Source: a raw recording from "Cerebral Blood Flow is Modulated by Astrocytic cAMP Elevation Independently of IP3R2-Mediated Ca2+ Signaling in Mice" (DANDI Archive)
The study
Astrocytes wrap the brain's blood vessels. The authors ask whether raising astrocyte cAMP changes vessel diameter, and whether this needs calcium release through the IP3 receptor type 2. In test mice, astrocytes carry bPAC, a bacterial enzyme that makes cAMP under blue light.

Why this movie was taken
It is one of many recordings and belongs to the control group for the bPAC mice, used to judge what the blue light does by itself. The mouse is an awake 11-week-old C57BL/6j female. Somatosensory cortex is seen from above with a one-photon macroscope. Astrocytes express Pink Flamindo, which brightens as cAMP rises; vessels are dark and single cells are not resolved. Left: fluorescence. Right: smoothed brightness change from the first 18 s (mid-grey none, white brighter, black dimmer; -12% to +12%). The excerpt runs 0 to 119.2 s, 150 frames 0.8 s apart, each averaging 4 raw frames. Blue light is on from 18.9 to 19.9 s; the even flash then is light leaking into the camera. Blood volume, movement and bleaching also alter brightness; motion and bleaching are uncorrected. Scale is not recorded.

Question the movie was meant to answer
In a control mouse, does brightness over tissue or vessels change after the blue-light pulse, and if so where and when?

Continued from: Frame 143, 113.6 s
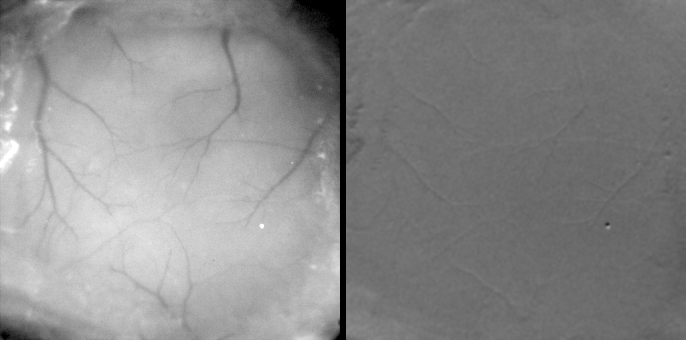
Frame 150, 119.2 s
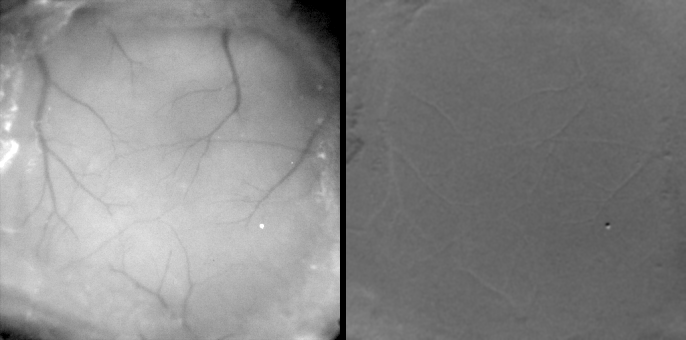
The astrocytes end the excerpt with no sign of a cAMP rise, almost 100 s after the pulse. Tissue Pink Flamindo stays about 2% below baseline and sinks to 2.3% by 117.6 s, most in central and lower cortex. Because this dimming now persists and tops a slow, uneven decline, bleaching deserves more weight than I gave it at 113.6 s. Other control recordings end 1 to 2% low, including this mouse under anaesthesia, though more blood or falling cAMP cannot be excluded, and a small cAMP rise could be hidden beneath it.

Oblique vessels and the bright speck retain their edges, so the slow offset persists. The lower left trunk and the vein-like branch of the lower tree turn faintly bright from about 116 s, as at 97 to 99 s, probably another regional change in venous blood.

In this control, then, the only change clearly caused by the pulse is the flash and its brief tail. Two thin vessels, probably arteries, were at their darkest between 20 and 23 s, but a movement-like episode preceded the pulse and the oblique one darkened again at 67 s, so light need not be the cause. The trunks' later swings resemble those before the pulse, so they are probably spontaneous, though one recording cannot exclude a weak light effect.

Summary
Astrocytes wrap cortical vessels with endfeet, so a cAMP rise inside them could alter vessel calibre. Pink Flamindo pools cAMP from many astrocytes, while haemoglobin darkens the vessels, so blood volume, oxygenation and movement also alter brightness. Before the pulse, tissue swung by about 1%, and the large pial trees brightened by roughly 1% at 16.0 s, fading by 18.4 s. The blue flash drove nearly the whole map past +12% at 19.2 s. Tissue was still 3 to 5% high at 20.0 s and near baseline by 20.8 s, and no sustained cAMP rise followed. Faint dark vessel lines outlasted the flash; two thin vessels, probably arteries, stayed dark longest, to about 23 to 24 s. Brief brightening of the trunks, roughly 1%, returned at about 62 to 65, 72, 83 to 85, 89 to 90, 106 to 107 and 112 s, probably as veins lost blood or gained oxygen when the awake mouse moved. Tissue declined unevenly to 2.3% below baseline by 119.2 s, probably partly from bleaching, while the whole view drifted slightly.

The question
Partly answered. The only change clearly caused by the pulse is the flash at 19.2 s and its tail at 20.0 s, over tissue and, more weakly, vessels. By 20.8 s tissue is near baseline, whereas a bPAC mouse recorded the same way is still about 11% bright. Over vessels, dark lines of 0.2 to 0.5% follow from 20.8 s, last in a thin oblique and a thin mid-cortical vessel, and are gone within about 5 s of the pulse. They fit slight dilation, but the movement-like episode at 16.0 s could have caused it, and a second awake recording of this mouse does not repeat it. Later changes do occur: trunks brighten repeatedly (64.0 s, for example) and tissue slowly dims (119.2 s). The 16.0 s episode shows that such trunk swings arise without light, and the dimming has no onset at the pulse. The flash hides any response during the light, uncorrected motion and bleaching could mask a weak one, and one recording cannot exclude it.

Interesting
1. The large trunks brighten together in irregular episodes lasting a few seconds, six of them after 60 s. Focus is not the main cause, since a trunk's summed darkness falls by about 10 to 20%, small bright specks stay sharp and two thin vessels barely change. Venous blood loss at movement onset, as reported in other awake mice [PMC11931294], is likely; oxygenation could contribute. Behavioural video and diameter measurements with labelled plasma would test this.

2. The thin oblique and mid-cortical vessels reach their darkest of the whole excerpt at 20 to 23 s. Arterial dilation after movement [PMC8802326] and blue light relaxing vessel muscle directly [PMC5290324] are both possible. The oblique vessel darkens again at about 67 s, after a lightless episode, which favours movement, but the mid-cortical one does not. Many pulses sorted by movement would separate them.

3. The view shifts gradually. The bright speck's paired edges are faint from about 36 s and strong by 90.4 s, so the offset began earlier than the 92 s I gave. The window rim shifts as much as the vessels, so head or microscope drift is likelier than swelling or movement of the brain within the skull.

